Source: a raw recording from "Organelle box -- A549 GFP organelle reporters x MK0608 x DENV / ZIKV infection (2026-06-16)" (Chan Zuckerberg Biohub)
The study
Live human A549 lung adenocarcinoma cells, each well carrying one GFP organelle marker and one mCherry virus reporter, are filmed with or without dengue or Zika virus, in DMSO (vehicle) or MK-0608, an inhibitor of viral genome replication.

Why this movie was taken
It is one of 16 fields of Zika virus with 30 µM MK-0608; companion wells hold Zika with DMSO and uninfected cells with DMSO or MK-0608. Top left: GFP-SEC61B (endoplasmic reticulum), maximum projection that may not span the whole cell depth. Top right: label-free phase, one plane. Bottom left: mCherry pAL17, a Zika translocation sensor; from general knowledge, such sensors are anchored in the ER and enter the nucleus once cut by viral protease. Bottom right: merge, GFP green, mCherry magenta. Spinning disk, 0.353 µm per pixel. Only 4 frames, at 0, 6, 12 and 18 h after the first; filming began a few hours after virus was added, dose not given. Cells can move, divide or detach unseen between frames. Contrast is fixed, gamma 0.7, bright parts may saturate; bleaching, drift and focus are uncorrected. Fields of one well may overlap and are not independent replicates.

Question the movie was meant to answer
With virus and MK-0608 both present, do sensor location, ER pattern or cell appearance change over 18 h, and in which cells?

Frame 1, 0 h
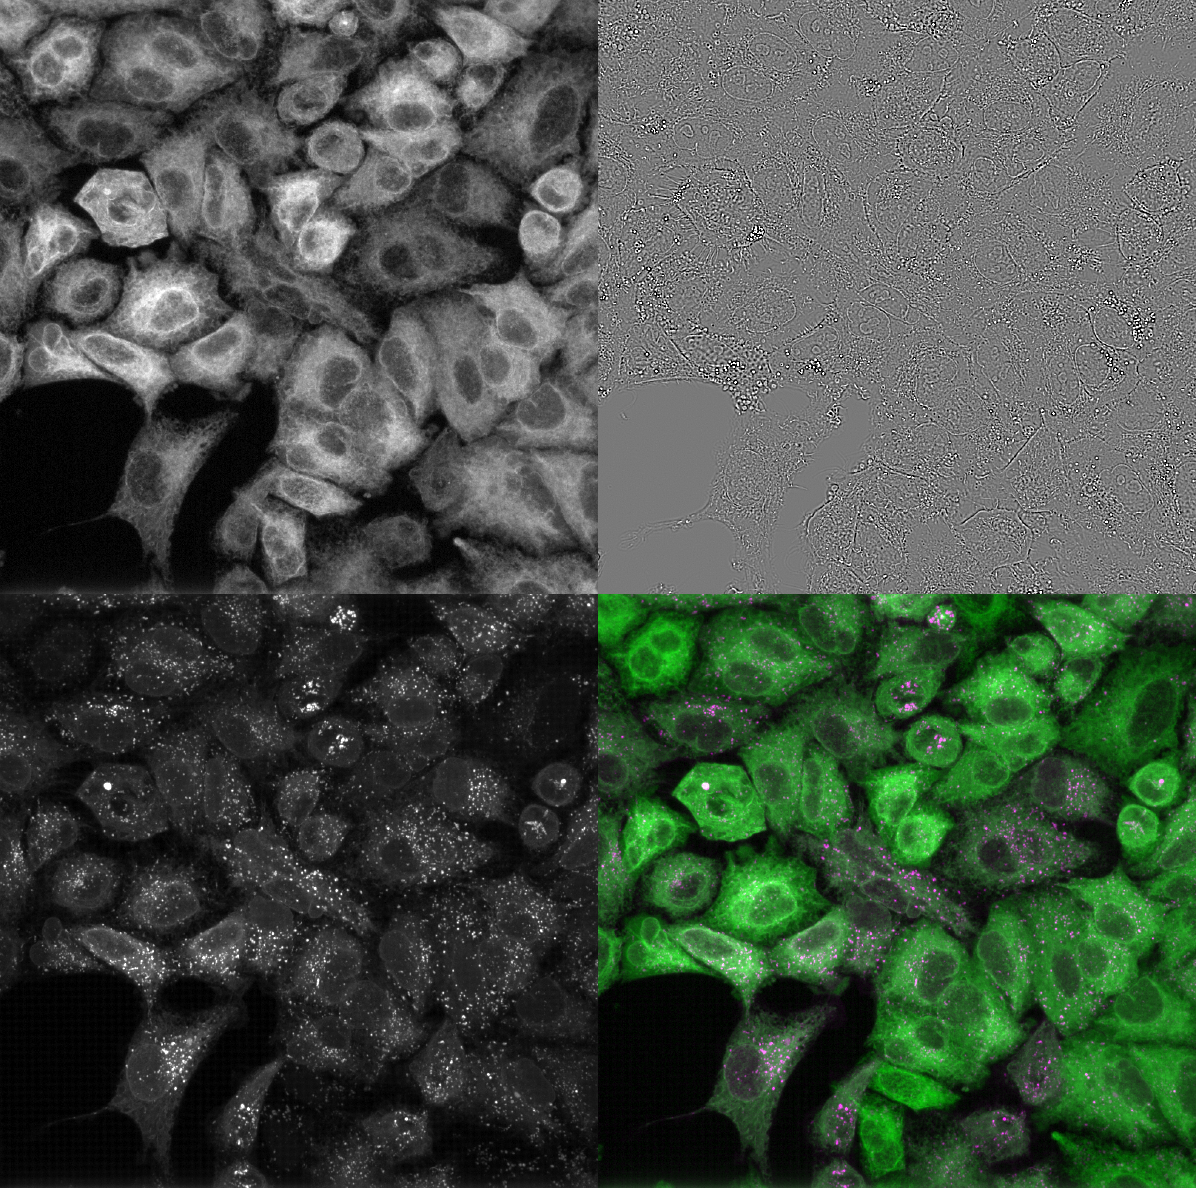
These A549 lung carcinoma cells carry two reporters on one membrane system. SEC61B, a subunit of the ER protein-import channel, outlines the nuclear envelope and the ER sheets and tubules. The Zika sensor should sit on that ER until the viral protease NS2B-NS3 cuts it, freeing mCherry to enter the nucleus. Zika translates and replicates its RNA at the ER, so infection should both reshape this organelle and trip the sensor. MK-0608, a nucleoside analogue, blocks viral RNA synthesis but not the protease itself, so a quiet sensor would mean that little protease has accumulated, through drug action or because a cell was never infected.

At this first time point the cells form a nearly confluent sheet beside an open gap. Most are spread, with ER dense around dark nuclei and thinning toward the edges, and SEC61B level varies widely between neighbours. The sensor gives a faint cytoplasmic and nuclear-rim signal plus many bright puncta, probably mCherry held in lysosomes, though aggregates are possible; uninfected cells carry the same puncta, so they do not report virus. No nucleus clearly outshines its cytoplasm, and the faint nuclear haze also occurs in uninfected cells. One compact cell holding a single large sensor body is probably in mitosis: it has no complete nuclear envelope, and its ER surrounds a dark, divided central mass like condensed chromosomes. Other compact, round cells with clustered puncta may be newly divided or loosely attached.

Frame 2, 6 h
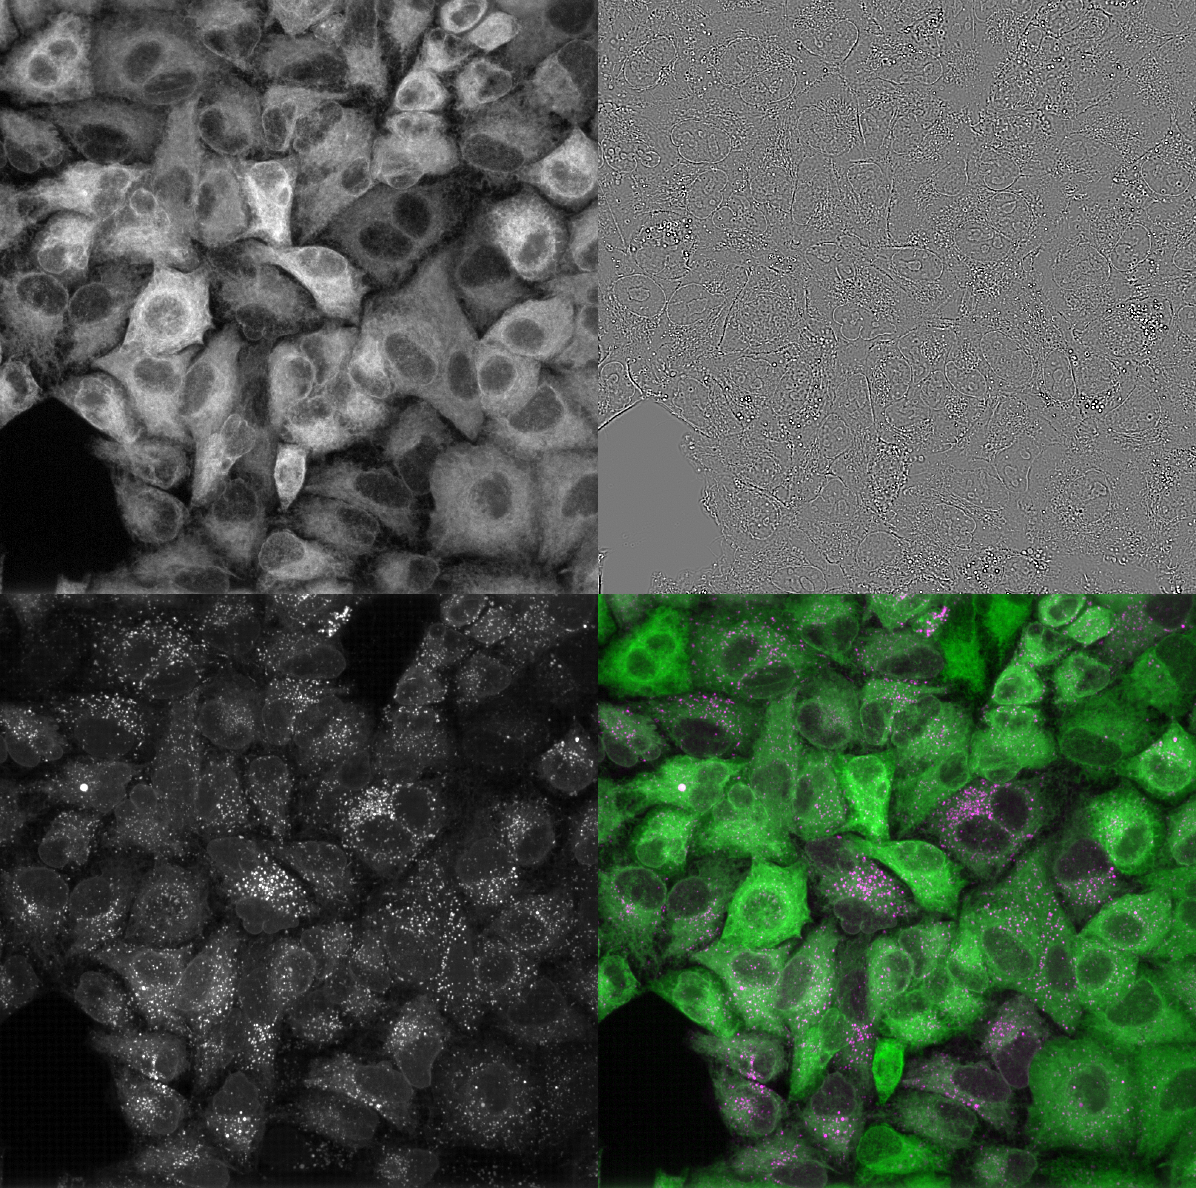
The sheet is behaving like a healthy, motile and dividing epithelial culture, with no sign yet of viral protease activity. Cells have moved into much of the open gap, now occupying the space around the formerly isolated cell, probably by migration and spreading, perhaps with unseen divisions. The probable mitotic cell seems to have finished dividing: its single large sensor body now lies in a spread interphase cell, beside a neighbour that may be its sister. A compact pair at the opposite edge also seems to reappear as spread cells, which fits recent division or reattachment.

The sensor remains in cytoplasm, nuclear rims and puncta, and no nucleus clearly exceeds its cytoplasm. Puncta crowd beside the nucleus in some SEC61B-low cells, probably through lysosomal clustering or cell-to-cell variation. SEC61B still outlines intact nuclear envelopes and reticular ER, without compact patches. In two companion Zika fields without drug, compact juxtanuclear SEC61B patches, and in some cells nuclear mCherry, have already begun to appear by this time. The quiet state here therefore probably reflects MK-0608 slowing the virus, although the drug-free fields were sparser and the dose per cell is unknown. Some SEC61B-positive cells show almost no sensor, so they cannot report cleavage.

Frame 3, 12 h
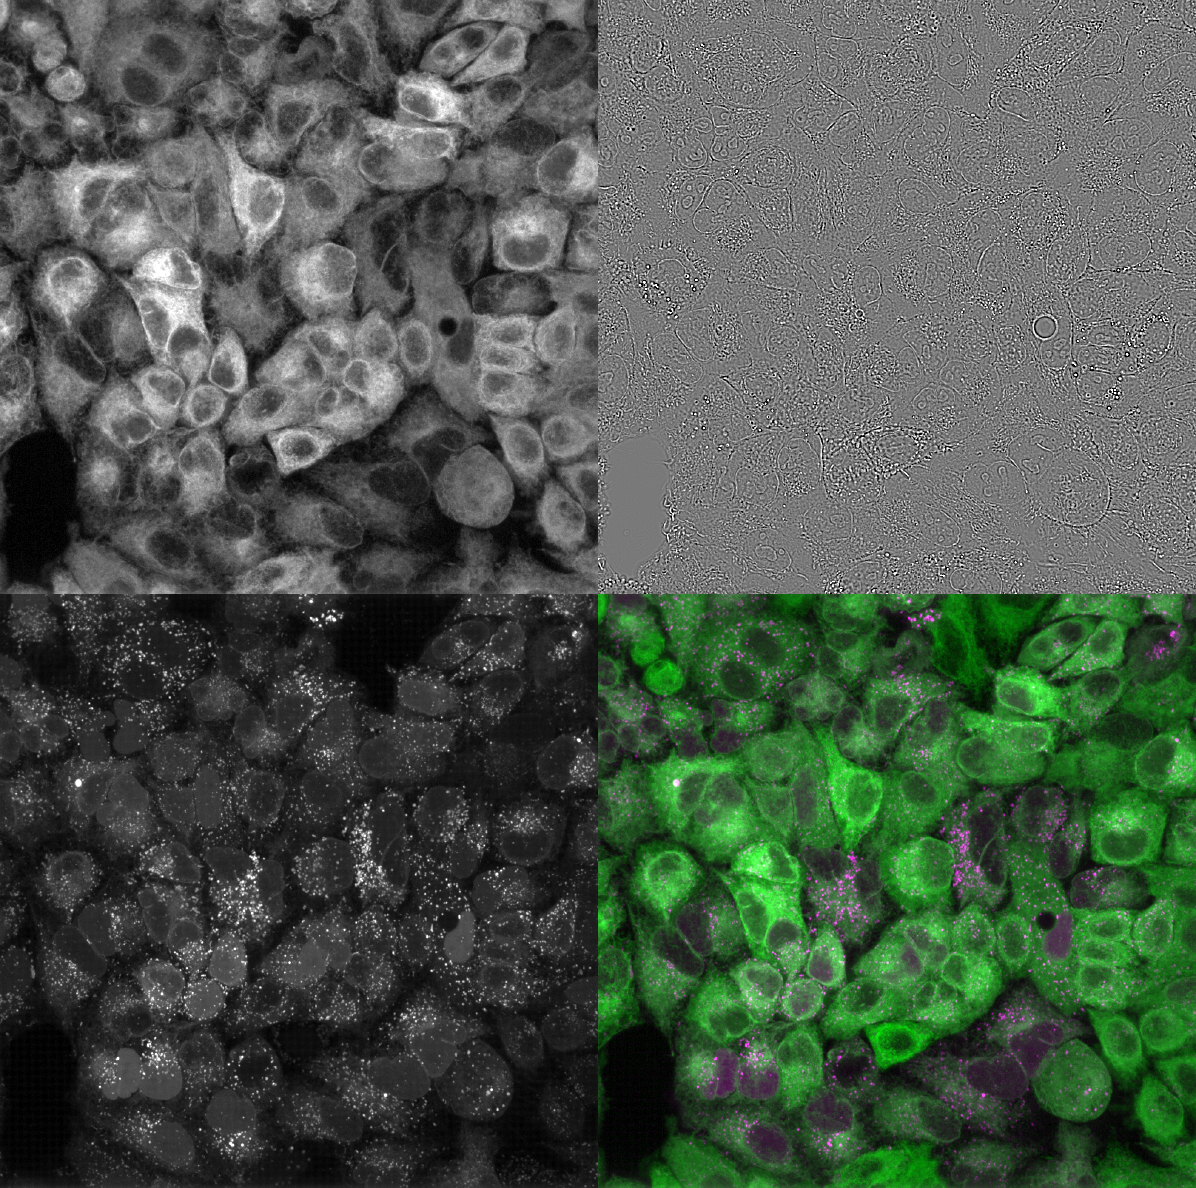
In a subset of cells the sensor now appears to have been tripped. Near the narrowing gap, a neighbouring pair of nuclei and several others in the central and lower sheet fill smoothly with mCherry above their cytoplasm, while many neighbours keep dark nuclei. This fits NS2B-NS3 cutting the sensor and releasing mCherry for nuclear import. Uninfected cells, with or without MK-0608, show no such filling, so leaky, virus-independent cleavage is unlikely. The drug therefore does not block protease build-up completely; in Vero cells its half-effective dose is several micromolar [PMC4862633], so some viral RNA synthesis may escape at 30 µM, or protease made from incoming genomes may contribute.

ER remodelling has begun in some of the same cells. The responding pair beside the gap already gathers SEC61B into a brighter mass next to each nucleus, and a few small cells elsewhere hold compact SEC61B patches, while the elongated responder and many others keep even ER. Sensor release therefore does not clearly come before ER change; six-hour steps leave the order open. Both responses are much rarer than in drug-free Zika wells at this time, which fits a delay by MK-0608.

The elongated responder holds one round vacuole excluding SEC61B and sensor, but uninfected cells can hold similar vacuoles. A broad flat cell has probably rounded up, losing its clear nuclear outline, perhaps for mitosis, though detachment is possible. The sheet keeps closing the gap.

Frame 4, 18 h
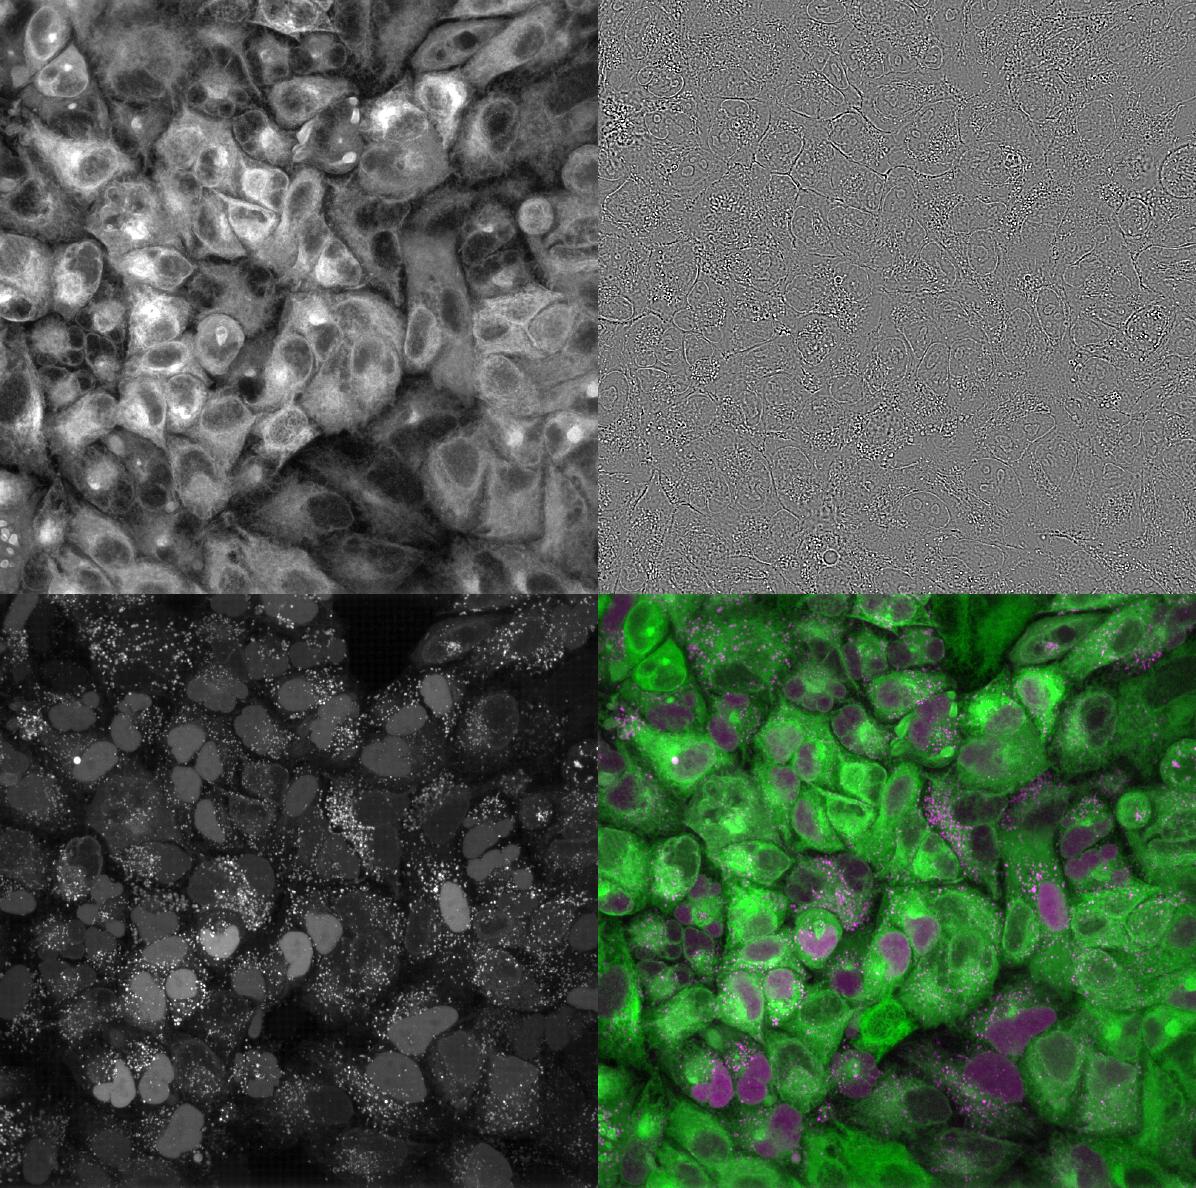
Protease activity has now spread through much of the sheet, and ER remodelling, begun in a few cells, is widespread. Many more nuclei hold mCherry, and early responders have brightened further, nearly two-fold in the pair near the former gap and in the elongated cell, as expected if NS2B-NS3 keeps cutting newly made sensor. Some neighbours still keep dark nuclei.

SEC61B now gathers into dense patches beside many nuclei, and several sensor-positive nuclei are indented around them. In other work, Zika concentrates ER into perinuclear compartments rich in viral proteins and double-stranded RNA [PMC10754076, PMC7708840], so this probably reflects advancing infection. Uninfected wells, with or without MK-0608, stay free of dense patches and of nuclear filling, so neither the drug nor SEC61B overexpression alone explains them. Lobed nuclei are different: uninfected A549 cells show them too, so lobing alone does not mark infection. Drug-free Zika fields reached a similar state about six hours earlier, which fits MK-0608 delaying infection without stopping it. The elongated responder keeps fairly even ER, so cleavage does not require compact ER patches.

Its vacuole is gone, so it was transient. Two spread cells with filled nuclei occupy the rounded cell's place, supporting mitosis, and the lower gap has closed.

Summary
In these A549 cells, SEC61B marks the ER, where Zika makes its proteins and copies its RNA. The mCherry sensor should sit on the same membrane until the viral protease NS2B-NS3 cuts it, letting mCherry enter the nucleus. At 0 and 6 h the cells migrated into the open gap and at least one probably divided, their ER stayed reticular, and the sensor remained in cytoplasm, nuclear rims and puncta. By 12 h a subset of nuclei had filled with mCherry, and some of those cells, including the pair beside the gap, already gathered SEC61B next to the nucleus. By 18 h many more nuclei were filled, early responders were nearly twice as bright, and dense SEC61B patches sat beside many nuclei, several of them indented. The sheet stayed nearly confluent, without widespread detachment. Uninfected cells, with or without MK-0608, showed neither change. Drug-free Zika fields showed both about six hours earlier. MK-0608 therefore probably slowed infection without stopping protease build-up or ER remodelling. Which of the two responses comes first in a given cell cannot be read from six-hour steps.

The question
Largely answered. Sensor location changes clearly: no convincing nuclear filling at 0 or 6 h, a subset of cells at 12 h, and much of the sheet at 18 h. The ER pattern changes over the same period, with the first juxtanuclear SEC61B gathering at 12 h and dense patches in many cells at 18 h, though some responders, such as the elongated cell, keep even ER. Phase shows crowding and occasional rounding but no general cell death. Some nuclei stay dark; those cells may be uninfected, early or poor in sensor. One field each of uninfected DMSO and uninfected MK-0608 cells stayed negative, so both changes can be assigned to Zika with fair confidence. A second drug-treated Zika field repeated them, and two drug-free Zika fields were ahead by about one frame. The size of the delay is uncertain, because each condition is one well and the drug-free fields were sparser, which may have changed the virus dose per cell.

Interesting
1. Responding nuclei are indented around SEC61B patches at 18 h, as in drug-free Zika cells. Compact replication-site membrane may press on the nucleus. Fairly sure the patches are linked to infection, unsure of the mechanism. Lobed nuclei alone are not evidence, since uninfected A549 cells have them. Stain for double-stranded RNA, NS3 and lamin.

2. Bright sensor puncta persist beside filled nuclei, and one large body seems to survive all four frames, through a probable division, next to a filled nucleus at 18 h. This pool may be lysosomal or aggregated, out of the protease's reach; puncta also occur in uninfected cells. Fairly sure it persists, unsure of its identity. Test with LAMP1 or LysoTracker, and a protease-dead or uncleavable sensor.

3. ER patches and nuclear mCherry are not locked together: the elongated cell fills its nucleus without a patch, while in drug-free fields many patches appear at 6 h, when nuclear filling is still weak. In other work, Zika proteins NS1 to NS4B can gather the ER without the viral polymerase [PMC10754076], so the patches may report viral protein load and not RNA copying itself. Moderate confidence. Film every 10 to 20 minutes with and without drug, then stain the same cells for double-stranded RNA and NS3.

